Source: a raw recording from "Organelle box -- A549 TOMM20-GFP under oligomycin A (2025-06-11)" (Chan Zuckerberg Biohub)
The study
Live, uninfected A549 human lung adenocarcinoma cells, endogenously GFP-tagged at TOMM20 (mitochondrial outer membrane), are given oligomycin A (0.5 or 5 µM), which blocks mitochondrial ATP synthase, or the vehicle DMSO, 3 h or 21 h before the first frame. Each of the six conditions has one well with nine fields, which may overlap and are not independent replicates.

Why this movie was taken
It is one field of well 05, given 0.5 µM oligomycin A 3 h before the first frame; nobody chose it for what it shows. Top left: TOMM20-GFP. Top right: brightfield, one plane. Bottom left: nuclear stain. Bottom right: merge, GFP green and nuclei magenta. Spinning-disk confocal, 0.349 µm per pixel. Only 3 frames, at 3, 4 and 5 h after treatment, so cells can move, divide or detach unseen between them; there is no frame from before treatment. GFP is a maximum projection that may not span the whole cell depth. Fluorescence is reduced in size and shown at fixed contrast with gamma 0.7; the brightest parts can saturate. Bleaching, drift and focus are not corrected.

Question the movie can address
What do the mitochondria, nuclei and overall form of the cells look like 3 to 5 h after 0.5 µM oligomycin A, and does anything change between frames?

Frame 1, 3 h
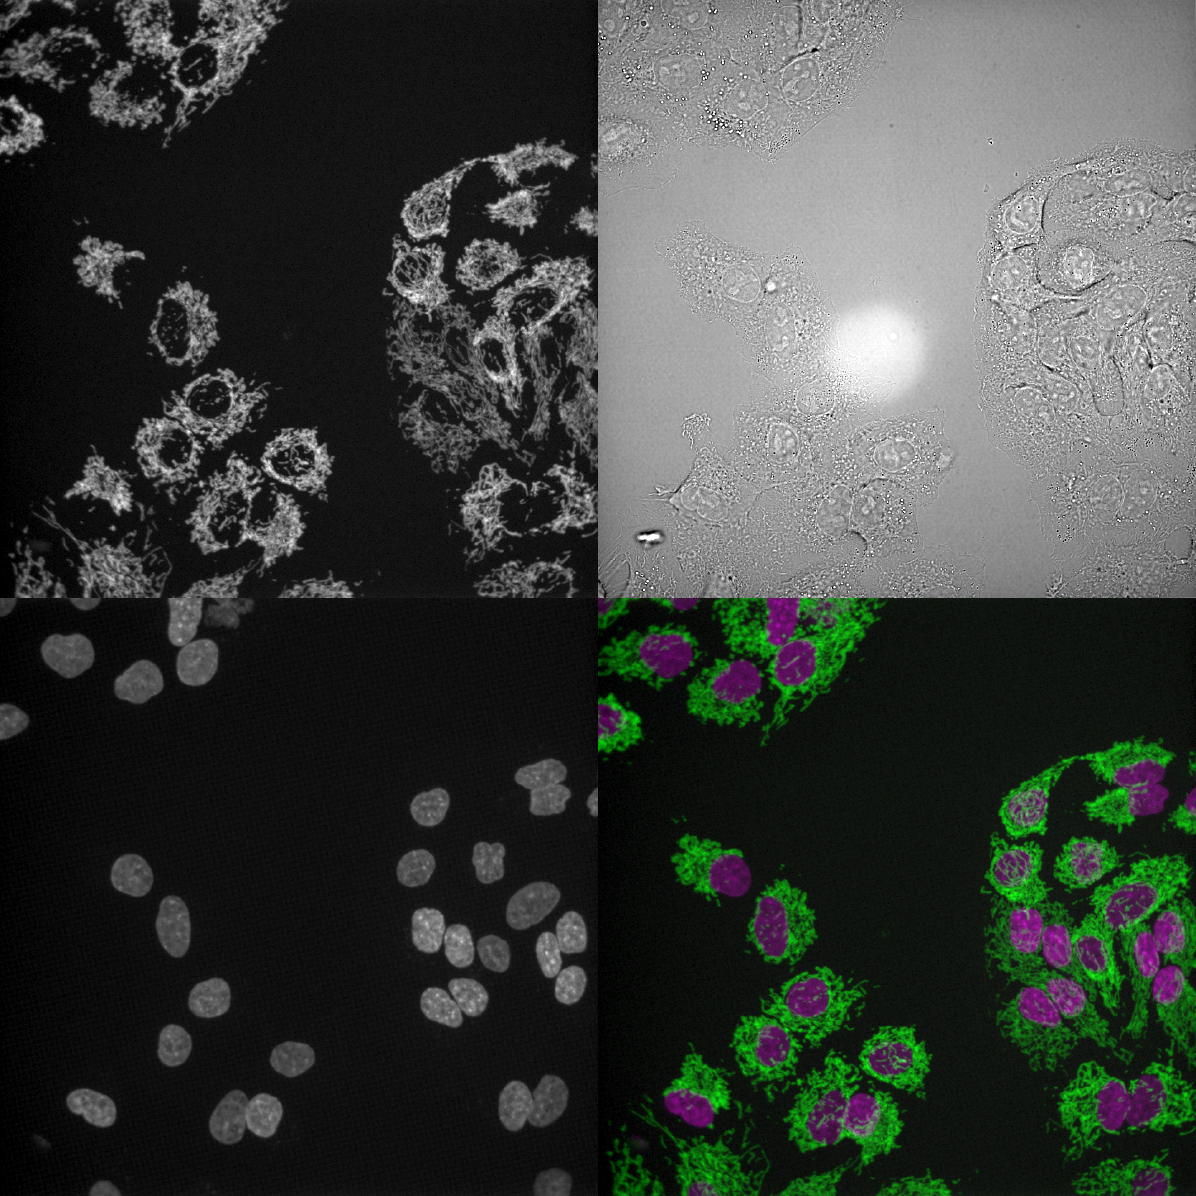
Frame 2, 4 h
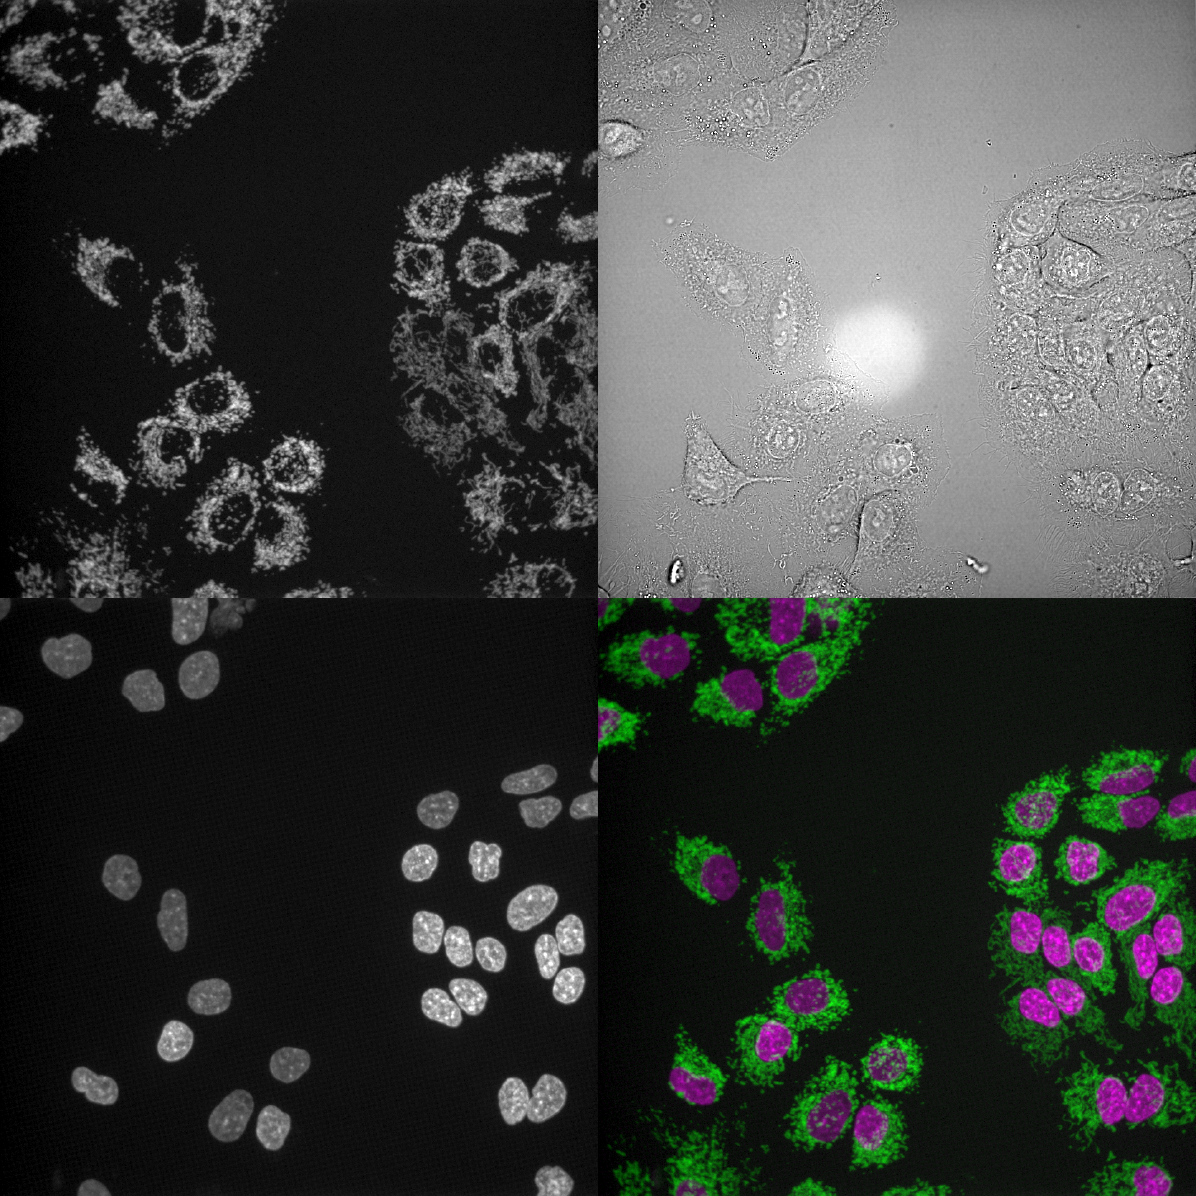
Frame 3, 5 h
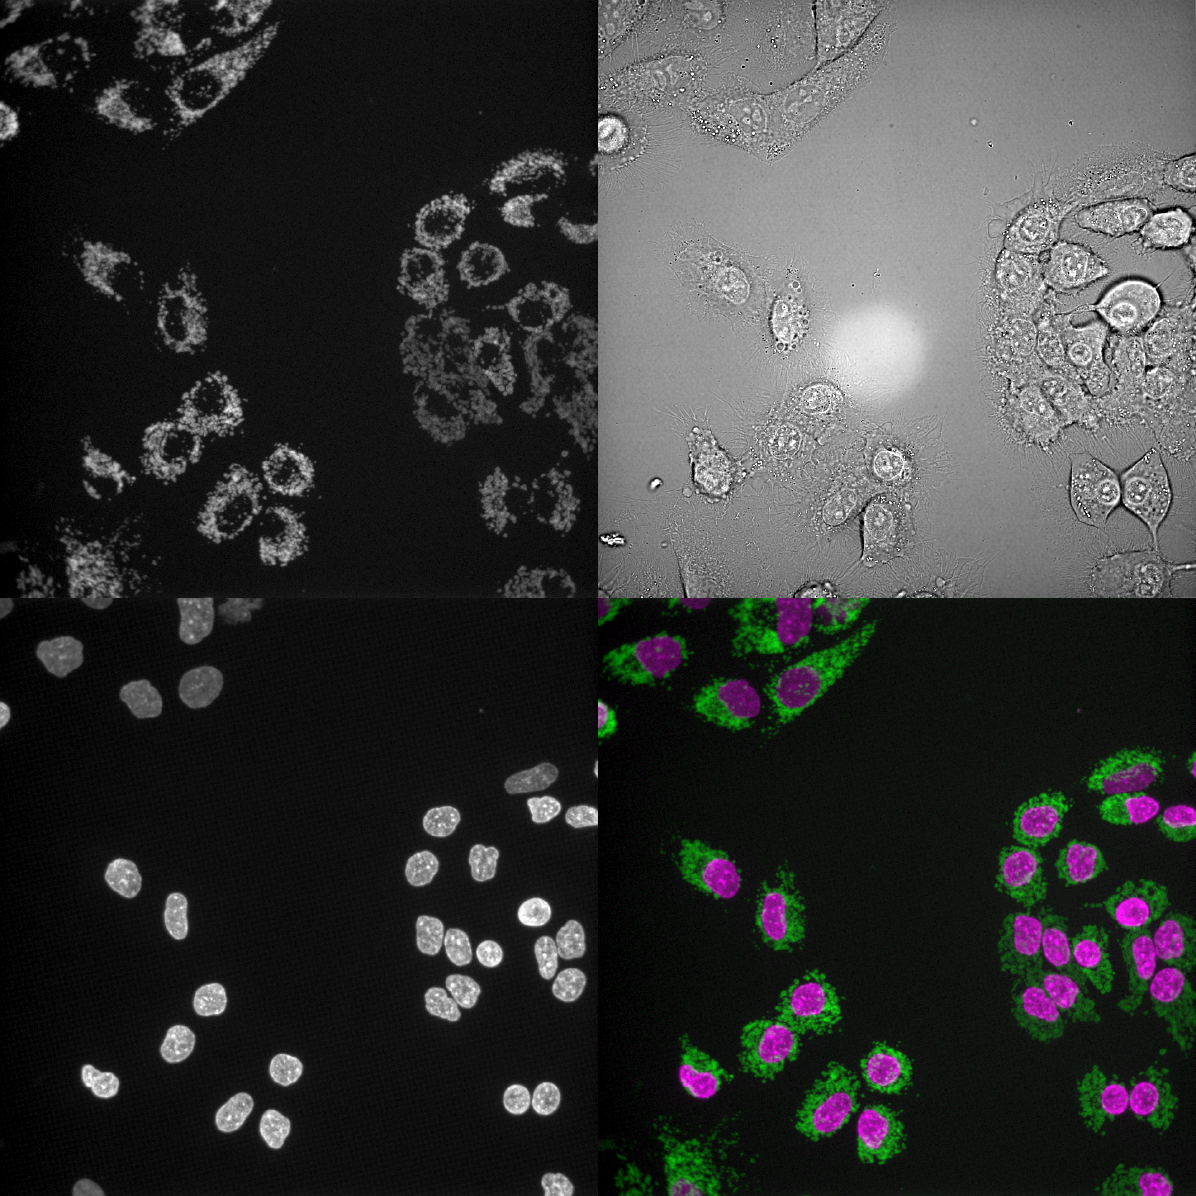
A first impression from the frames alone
Mitochondrial fragmentation, dye gain and contraction can be separated: upper-left cells fragment without brighter nuclei or much contraction. In the frames, upper-left cells lose long TOMM20 tubules by 4 h and have coarse, short mitochondria by 5 h. Their nuclei stay dim and large, and most of the cells stay spread. Most left-hand cells also have shortened mitochondria at 4 h, before their nuclei brighten. Dye gain and contraction are therefore not needed for fragmentation in these cells. Inference: fragmentation is a shared early response to light, culture stress or drug, while dye accumulation and contraction are later, cell-dependent steps. DNA-dye phototoxicity alone then explains the mitochondrial change poorly.

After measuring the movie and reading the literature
Mitochondria can shorten before nuclei gain dye
In lung cancer cells filmed hourly after a low dose of oligomycin, 34 of 35 cells whose nuclei had not brightened at the second image already had more dot-like mitochondria, but a milder form of this also occurred in untreated cells, so the cause is not settled.

What could not be tested comes first. There is no dark or dye-free control, no replicate well, no frame before treatment and no raw z-stack. The order of events can be checked; their cause cannot.

Oligomycin blocks mitochondrial ATP synthase and is reported to fragment mitochondria (PMC7914502). The first reader claimed that fragmentation, dye gain and contraction come apart.

In the upper-left group, the three whole nuclei gain no dye by 5 h, though a fourth, edge-cut one does. One cell clearly loses its long tubules by 4 h. The other two are weak: the patch-wide change is within error and one cell is back at its starting score at 5 h. These cells do contract: retraction fibres and gaps appear, and two of three nuclei lose about 17% of their area. That part of the claim fails, although they contract less than the left-hand cells. Of seven left-hand cells still dye-stable at 4 h, six score lower, but four of the seven had begun a small rise.

The separation is better supported across the three 0.5 µM fields of this well. At 4 h, 34 of 35 dye-stable cells had more dot-like mitochondria, and 20 of 21 under a stricter dye limit. Among those that had also kept their mitochondrial footprint and nuclear area, 14 of 15 did. Requiring undiminished fine contrast leaves 8 of 9, six from one field, where break-up is plain by eye. Projection or blur could contribute, most in thickening cells, but is unlikely to explain these.

The control weakens the meaning. In the DMSO 3 h field 20 of 26 dye-stable cells also shift, by about a third as much; DMSO cells also gain dye and round up. At the first frame 0.5 µM cells match DMSO, so three hours of drug alone showed nothing measurable. Among uncontracted cells the DMSO shift rises to -0.015 in 6 of 6, narrowing the gap. The 5 µM field starts with short mitochondria and contracts with no further dye gain. A drug contribution on top of a shared stress is the likeliest reading, but only an inference.

The first reader's rejection of dye phototoxicity goes too far. All nuclei carried dye and were imaged from frame 1, and in field 002000 cells gaining more dye shortened more (rho -0.77). A dye rise is not a prerequisite; dye itself is not cleared.

Variable dye efflux in A549 (PMC5113006) and fragmentation by blue light (PMC6277708) are known. What remains is the order of the three events in single cells, useful mainly as a caution for this dataset.

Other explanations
A. Light or culture stress alone, no drug effect (25%). For: DMSO cells shorten (20/26), gain dye above 1.5x (19 of 30 by 5 h), lose GFP and round up; 0.5 µM equals DMSO at the first frame. Against: smaller fall in DMSO; 5 µM short before the first image. Well differences could produce both.
B. Dye-sensitised phototoxicity drives shortening (10%). For: every nucleus carries dye from frame 1, so low dye is not zero dye; rho -0.77 in 002000 and -0.38 in DMSO. Against: shortening precedes the rise; in main the 13 cells already above 1.5x at 4 h fell no more (-0.015) than the 12 stable cells (about -0.02). Not excluded; the first reader's dismissal goes too far.
C. Defocus, bleaching or display artefact (5%). For: blur lowers the score; fine contrast fell in part of the upper-left group. Against: 8 of 9 uncontracted dye-stable cells with contrast kept still fell, and dimming has no effect.
D. Contraction or projection makes tubules look shorter (5%). The maximum projection overlaps tubules and turns upright ones into dots, most in thickening cells. For: GFP footprint of dye-stable cells had already fallen to 0.81-0.93 at 4 h. Against: 14 of 15 uncontracted cells still fell, and DMSO 3 h lost as much footprint (0.86) with less shortening.
E. Unequal light from overlapping fields: no convincing overlap with 001001 or 002000 by a crude template match; other fields not tested.

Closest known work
NEAREST: PMC7914502, opened: SH-SY5Y cells, 3 µM oligomycin 24 h, live high-content imaging; fragmented mitochondria increase against DMSO. Same: drug and outcome. Differs: cell type, dose, single endpoint, no dye or contraction timing. What is left as new: only the order of shortening, dye rise and contraction in the same A549 cells.
PMC6277708, opened: blue light (450 nm, 12 h) fragments mitochondria in R28 cells, prevented by Drp1 inhibition. Same: light can do it. Differs: cell type, long exposure, no oligomycin or DNA dye.
PMC5113006, opened: A549 cells vary in ABCG2-dependent Hoechst efflux (side population about 18-20%). Same: cell line, cell-dependent dye level. Differs: flow cytometry, no mitochondria; the stain here is unnamed.
PMC3756282, opened: ABCG2 inhibition alters Hoechst extrusion in cisplatin-resistant A549; no mitochondrial time course.
PMC5346411, opened: loss of membrane potential (CCCP) fragments mitochondria in 143B cells.
PMC11468280, opened: Hoechst dose and light in long imaging; proliferation, not mitochondria.
PMC11853634, opened: phototoxic pearl-necklace mitochondria in fibroblasts with red dyes; a different form.
PMC11567556, opened: organoid phototoxicity by gene expression.
PMC4686977, not opened (abstract): illumination changes contractility before shape.

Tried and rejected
Skeleton component length: networks merge, lengths meaningless; branch-end density in the same call rose in most 0.5 µM and DMSO cells but fell in 1 of the 3 upper-left cells at 4 h. Oriented 3.5 µm continuity: rises with blur and missed plain break-up in main at 5 h (down in 14 of 27), rising in two of the three upper-left cells; not counted either way, but it does not support the claim there. Object major axis in the upper-left patch: merged clumps, no trend (3.99>3.45>4.42 µm). GFP loss as a light-dose proxy: no link with dye in main (rho -0.06), positive in 001001, 002000 and 5 µM, confounded by contraction. Field-overlap search: inconclusive.

